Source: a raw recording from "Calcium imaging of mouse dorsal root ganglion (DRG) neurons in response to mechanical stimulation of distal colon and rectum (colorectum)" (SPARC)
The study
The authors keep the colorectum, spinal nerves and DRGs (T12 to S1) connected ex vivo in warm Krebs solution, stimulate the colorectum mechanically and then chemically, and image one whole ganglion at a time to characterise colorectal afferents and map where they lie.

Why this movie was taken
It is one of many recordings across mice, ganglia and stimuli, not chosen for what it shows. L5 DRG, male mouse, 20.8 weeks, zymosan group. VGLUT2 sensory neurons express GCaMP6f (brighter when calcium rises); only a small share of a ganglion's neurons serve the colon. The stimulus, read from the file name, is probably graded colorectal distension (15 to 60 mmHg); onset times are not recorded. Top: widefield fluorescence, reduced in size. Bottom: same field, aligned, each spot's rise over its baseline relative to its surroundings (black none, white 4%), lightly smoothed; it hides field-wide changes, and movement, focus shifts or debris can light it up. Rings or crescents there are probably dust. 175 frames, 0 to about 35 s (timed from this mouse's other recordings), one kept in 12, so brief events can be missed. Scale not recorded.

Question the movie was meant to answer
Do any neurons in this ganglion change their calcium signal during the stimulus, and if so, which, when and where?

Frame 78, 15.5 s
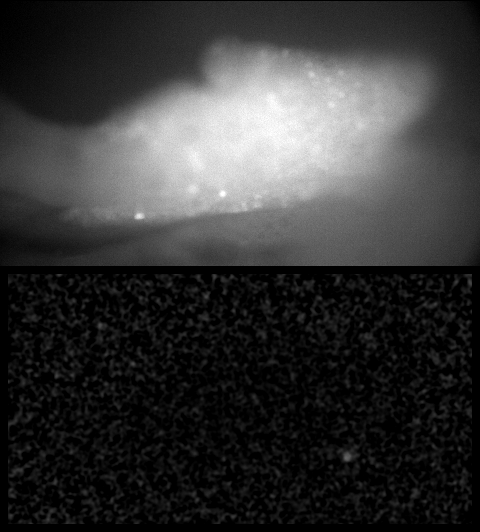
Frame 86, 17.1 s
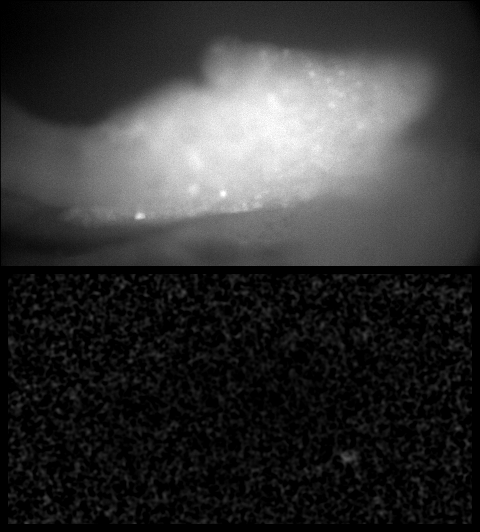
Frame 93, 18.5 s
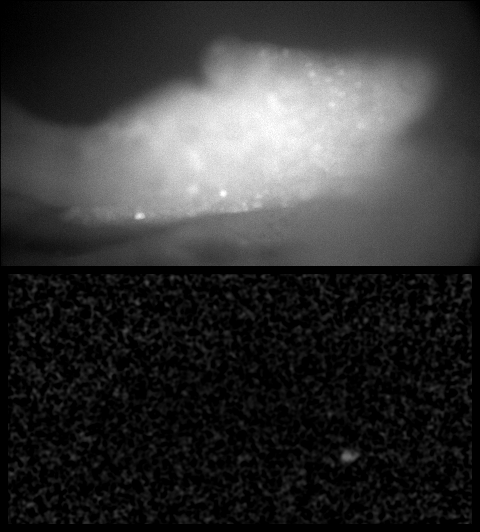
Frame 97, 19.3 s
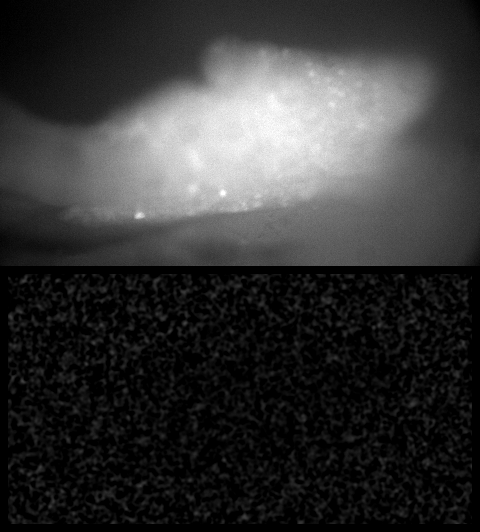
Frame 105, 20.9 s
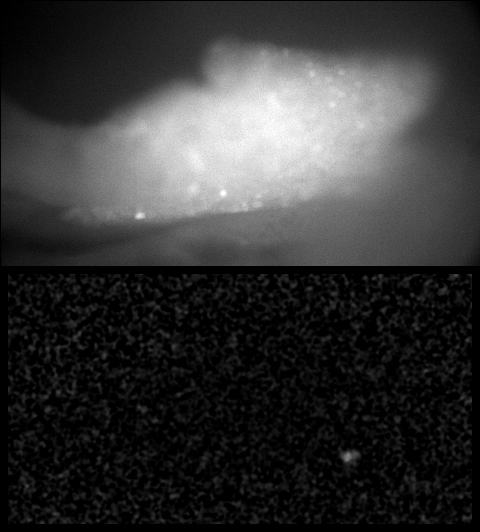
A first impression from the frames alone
One neuron shifts from sparse events to frequent irregular bursting at about 15.5 s. The rise map shows the same soma-sized site brightening a few times before 15.5 s, with silences of about four seconds, then every second or two to the end, strongest near 21.9, 29.8 and 31.6 s. No sharp soma changes with it. GCaMP6f reports calcium entry during spikes, so the simplest reading is an increase in bursting in a single cell. The later bursts are clumped and uneven and do not form a plateau. The cause is unknown: rising distension pressure, a spontaneous change of firing mode, or an injured or sensitised cell could each give this. The same site is active in this mouse's shear recording, which makes ongoing activity plausible.

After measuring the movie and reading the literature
An on-and-off sensory neuron during colon stretch
One spot the size of a nerve cell in a mouse spinal ganglion alternates between active and quiet spells; one spell begins about when the second step of colon stretch seems to start, but the spot was also very active at times when no stretch was applied, and it did not follow the stretch in the one repeat recording.

What could not be tested comes first: there is no unstimulated recording, valve log, full-rate trace or spike recording, so why this cell changes state is unknown. The one repeat distension recording went against a link to distension.

The cell itself is real. One soma-sized site on the lower flank of the L5 ganglion rises up to 6.6% against its surroundings in the deposited fluorescence, while random patches vary by about 0.3%, and its footprint stays in place. Neither the map's processing nor frame skipping is a likely source: raw and map agree (r=0.97), and 7 of 7 isolated events span 4-8 kept frames. That is near the 1.31 s measured by the authors for single spikes, so many events may be one or a few spikes; this is inference.

The reading 'sparse, then frequent' is too simple. Of 17 events, 4 fall in the first 5.4 s, 1 in the next ten, and 12 in the last twenty (0.74, 0.10 and 0.61/s); a single rate change is not supported. The site is active, then quiet, then active with larger signals.

Tissue movement gives the likely stimulus times: four growing steps near 7.4, 14.4, 20.5 and 27.1 s, with the same spacing in two other mice, where cells in one respond in steps 2-4. Here the quiet spell ends within a second of step 2, and the signal is larger in steps 2-4 than otherwise (p=0.006, chosen post hoc; p=0.029 if only time after step 2 is used). Yet event rate barely differs (0.63 against 0.48/s), and movement plus field brightness accounts for 29% of the variance, which either artefact or a driven cell could give.

In the shear recording the site is very active before flow, fires four small events during 22 s of flow, and rises to 7.5% eight seconds after it. In the repeat distension recording, in another focal plane and with weaker signal, it does not follow the steps (p=0.45) and has no event in the largest. Three of four clear changes of state are not at a distension step.

I favour ongoing irregular activity with spells that do not need distension (about 55%) over a high-threshold response on an ongoing background (about 33%), the class of all seven L5 cells in the group's 2019 paper. The nearest paper I opened shows spontaneous DRG calcium transients in inflammation. What is left is one further example, in one ganglion. Source passages read do not describe it; figures were unavailable.

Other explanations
1. Ongoing activity boosted by distension from the second step, like a high-threshold muscular afferent (about 33%). FOR: tissue movement gives steps at about 7.4-12.4 (weak), 14.4-18.8, 20.5-25.4 and 27.1-32.1 s, fitting four 5-s steps; two other mice move with the same spacing and one has cells responding in each of steps 2-4. Activity resumes under 1 s after step 2. Signal in steps 2-4 exceeds the rest (1.45%, p=0.006; steps chosen after seeing the data), and still does if only the time after step-2 onset is used (0.85%, p=0.029). Random patches reach at most 0.30%. Events are 1, 3, 3, 3 in steps 1-4. All seven L5 colorectal afferents in PMC6513768 were HT-muscular. AGAINST: event rate barely differs after step-2 onset (9 of 12 events in steps, 0.63/s against 0.48/s in gaps and after); the repeat fails (-0.01%, p=0.47 in the same window), with no obvious loss of sharpness in its fourth step; the rise before step 3 starts at about 19.8 s, some 0.5 s before movement.
2. Stimulus-off or recovery effect of flow (about 5%): only the 28 s onset in one movie.
3. Movement, focus or dust (under 5%). AGAINST IT: events occur in still periods, footprint is cell-like, and fast parts correlate weakly with movement (r=0.26, -0.12) and field brightness (-0.08). FOR IT: movement components plus field brightness explain 29, 39 and 19% of the site's variance in main, shear and repeat, and the slow correlation with movement is 0.51 in the main movie; a stimulus-driven cell would show this too.
4. Frame sampling (under 3%): see event widths.
5. Two overlapping cells (about 5%): same centroid, but a side lobe is seen.
Injury or zymosan inflammation may underlie the best explanation or rival 1; not testable with one zymosan mouse here.

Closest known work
Nearest: PMC11017743 (opened by keyword; abstract): spontaneous calcium transients in mouse L4 DRG in an inflammatory model, silenced by lidocaine on the nerve. Same kind of phenomenon; differs in being in vivo, GCaMP6s and not colon. Left as new: only one example in an ex vivo L5 ganglion attached to the colon. PMC6513768 (opened in part): same type of preparation and indicator; L5 colorectal cells rare (7 of 791), all HT-muscular; no spontaneous spells in passages read. PMC7991386 (opened in part): same laboratory and method; evoked responses. PMC12140901 (opened by keyword): clustered firing of adjacent DRG neurons after nerve injury; here one site. PMC3791392 (opened by keyword): maintained stretch of mouse colon gives ongoing calcium discharges in afferent endings; supports rival 1 in kind.

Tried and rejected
Lyr1 and Lyr2 distension as simultaneous planes: rejected, no correlation at lags up to 5 s (max r=0.13) and step times differ by about 3 s. First raw trace used the wrong panel offset and showed nothing; corrected in a check. Edge rows as a movement record: they show alignment fill, plus a row at the top that brightens from about 22 s in all four movies of this ganglion, an instrument effect. Earlier statement that field brightness does not follow the site is corrected: the field range is 1.39% and its slow correlation with the site is -0.49, fast -0.08. Lyr2 sharpness: plateaus and baseline are alike at the site (11.5-11.8); the gaps score higher, probably because fewer frames are averaged, so this is a weak test of focus. A check failed on a syntax error.

